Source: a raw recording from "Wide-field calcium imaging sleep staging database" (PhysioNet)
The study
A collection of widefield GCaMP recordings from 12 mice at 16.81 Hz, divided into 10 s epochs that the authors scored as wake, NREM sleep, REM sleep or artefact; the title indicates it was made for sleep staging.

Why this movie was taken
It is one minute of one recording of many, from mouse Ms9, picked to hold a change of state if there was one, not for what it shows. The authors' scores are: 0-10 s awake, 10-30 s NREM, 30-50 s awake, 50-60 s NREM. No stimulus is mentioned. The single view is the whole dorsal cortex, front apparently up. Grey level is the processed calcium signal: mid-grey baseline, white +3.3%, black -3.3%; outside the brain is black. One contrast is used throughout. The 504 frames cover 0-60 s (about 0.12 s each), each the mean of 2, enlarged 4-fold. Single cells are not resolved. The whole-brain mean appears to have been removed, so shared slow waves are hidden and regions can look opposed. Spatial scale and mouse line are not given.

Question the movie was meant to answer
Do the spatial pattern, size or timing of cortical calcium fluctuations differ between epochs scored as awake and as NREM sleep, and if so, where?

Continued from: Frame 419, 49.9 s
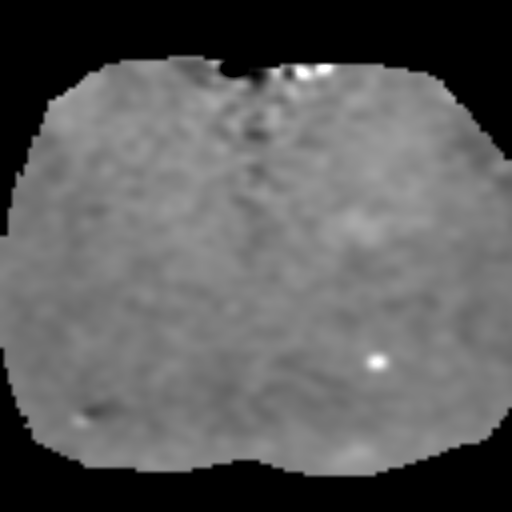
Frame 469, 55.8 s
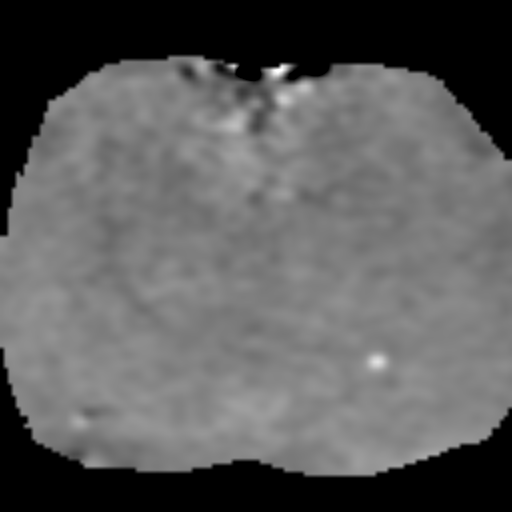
The sensorimotor cortex carries its activity across the 50 s boundary into the epoch scored NREM, so the label again marks no abrupt change. The rise begun at 49.9 s reaches 0.4-0.5% in right frontal-motor cortex. By 50.8 s it is strongest near the midline, 0.5-0.6% in medial motor cortex of both hemispheres and in right central somatosensory cortex. At 51.1-51.4 s the front has dropped and right central and parietal cortex is still up. At 51.9-52.4 s frontal-motor cortex rises again, 0.4-0.6% right and 0.25-0.3% left, and it is gone by 53.0 s. This front-centre-front order fits repeated slow waves or successive small movements.

A second event follows. From 54.2 to 55.1 s central somatosensory cortex rises on both sides, to about 0.75% right and 0.3% left near 54.5 s, while the posterior midline is about 0.45% low and the sinus darkens along its length. That suits a shared calcium rise exposed by mean subtraction, though the wider posterior part could include quieter retrosplenial cortex, and blood or motion remains possible. By 55.8 s the posterior midline has turned high. These events resemble the central episode of the first awake epoch in size and place, so they do not mark NREM.

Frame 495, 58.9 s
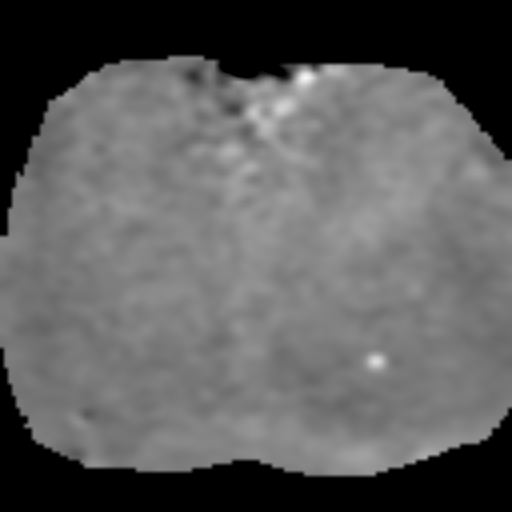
The sensorimotor cortex first falls relatively quiet while the whole midline turns high, then the right side slowly becomes active again, within the epoch scored NREM. At 56.2-57.0 s the medial frontal patch with its side branches, the sagittal sinus and the posterior midline are all raised, the last by about 0.45% at 56.6 s, while frontal-motor and central somatosensory cortex is 0.1-0.3% low on both sides. Vessels lack GCaMP, so this suits a shared calcium fall exposed by mean subtraction, the reverse of the dark midline at 54-55 s. Blood or motion could do the same, and retrosplenial firing may add to the broader posterior part.

By 57.5 s the cortex has evened out. At 57.9 s central somatosensory cortex is about 0.3% up on both sides, and a right anterior somatosensory patch then flickers at 0.2-0.4% until 58.9 s, when it reaches about 0.45% with a left match of 0.2%. Thalamic input may recruit these areas as a weak slow wave or during a small movement, and neither size nor place separates this from the awake-scored rise near 49 s. The midline is not low at 58.9 s, so this later rise was probably not part of a large shared one.

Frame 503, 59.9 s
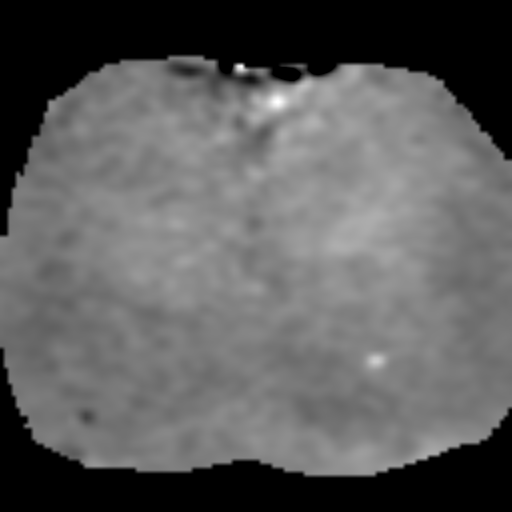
The right sensorimotor cortex builds its activity to one of the larger rises of the last 20 s, still within the epoch scored NREM. Calcium in right anterolateral and anterior somatosensory cortex climbs from about 0.4% at 59.1 s to 0.7-0.8% at 59.3-59.4 s, with frontal-motor cortex at 0.5-0.6%. Left frontal-motor cortex rises at the same moment, to about 0.2%. Activity then spreads inward and backward, so that central somatosensory cortex is about 0.5% up on the right and 0.3% on the left by 59.8-59.9 s, while left lateral and posterior cortex is lower. A slow wave moving from front to centre over about 0.4 s could do this, as could face then limb areas being recruited in a small movement. The two frontal sides rise together within the time resolution, as callosal or shared thalamic input predicts.

The medial frontal patch swings from high to a dark, branching, vein-like pattern by 59.8 s, but the sinus is not clearly low, so a shared rise has only weak support here and blood or motion also fits.

Across this minute large regional rises occur in both scored states; shared slow waves remain hidden.

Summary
The mouse's dorsal cortex works as linked areas: thalamic and callosal input makes neurons in matching regions fire together, and GCaMP reports their pooled calcium. From other work, arousal systems keep neurons depolarised in wakefulness, while in NREM sleep they alternate between firing and silence. Here the first awake epoch holds a bilateral central somatosensory episode from about 1.5 to 3.9 s, then a right anterior patch until 7.8 s. A right-led frontal-motor burst of about 0.9% runs from 10.9 to 13 s, early in NREM. Between 14 and 21 s, still NREM, front and centre alternate in pulses of 0.2-0.4 s, and at 25.8-26.5 s both frontal sides go about 0.5% low as posterior cortex rises, then reverse. Under the awake score, frontal-motor rises peak near 32.9, 35.1, 37.1, 38.8 and 41 s, the first as large as the NREM burst; at 44.9-45.1 s activity moves from medial frontal to central cortex. Similar activity crosses 50 s, and sensorimotor rises recur at 54.5 and 59.4 s under NREM. Small movements or slow waves could drive them.

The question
The movie answers only partly. Size: no reliable difference, since the largest frontal rises, 0.9% at 12.2 s (NREM) and 32.9 s (awake), are equal. Place: right-led anterior and central sensorimotor cortex dominates in both states, but the strongest bilateral front-back opposition, at 26 s, is in NREM. Timing: the clearest hint lies here. Right frontal fluctuations at 1-2.5 Hz are about 0.13% at 10-20 s and 0.06-0.08% in every other epoch, including the other two scored NREM. Across four recordings of this mouse they are only slightly larger in NREM than awake (medians 0.083 and 0.072%), with much overlap. No abrupt change marks 30 or 50 s; the 10 s boundary precedes a burst by about a second. Mean subtraction hides shared slow waves, the feature most expected to differ.

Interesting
1. Front and centre take turns, quickly at 14-20 s in NREM and once at 44.9-45.1 s awake. Under anaesthesia, delta waves run front to back and leave front and back opposed [PMC5648115]. Confidence in the alternation is high, in travel low, because the order varies (front first at 18.9 s, centre first at 15.2 s) and mean subtraction deepens opposition. Test with full-rate phase maps before subtraction, plus EEG and whisker or limb video.

2. Right sensorimotor cortex usually leads in size but not in time. The same right bias appears in the three other recordings of this mouse examined, across wake, NREM and REM, and its frontal part is not seen in single recordings of two other mice. It is therefore no mark of state. Uneven expression or optics is likely, a lasting neural asymmetry possible. Test by comparing baseline fluorescence and evoked responses on each side.

3. The midline sinus and veins go strongly low with some rises (12.2, 54.5 s) but not others of similar size (32.9, 59.4 s), and high at 56.5 s when sensorimotor cortex is quiet. They may reveal cortex-wide calcium changes hidden by mean subtraction, present in only some events. Confidence is moderate to low, since blood or motion also fits. Test by comparing vessel signal with the removed mean, reflectance-based haemoglobin and image displacement.

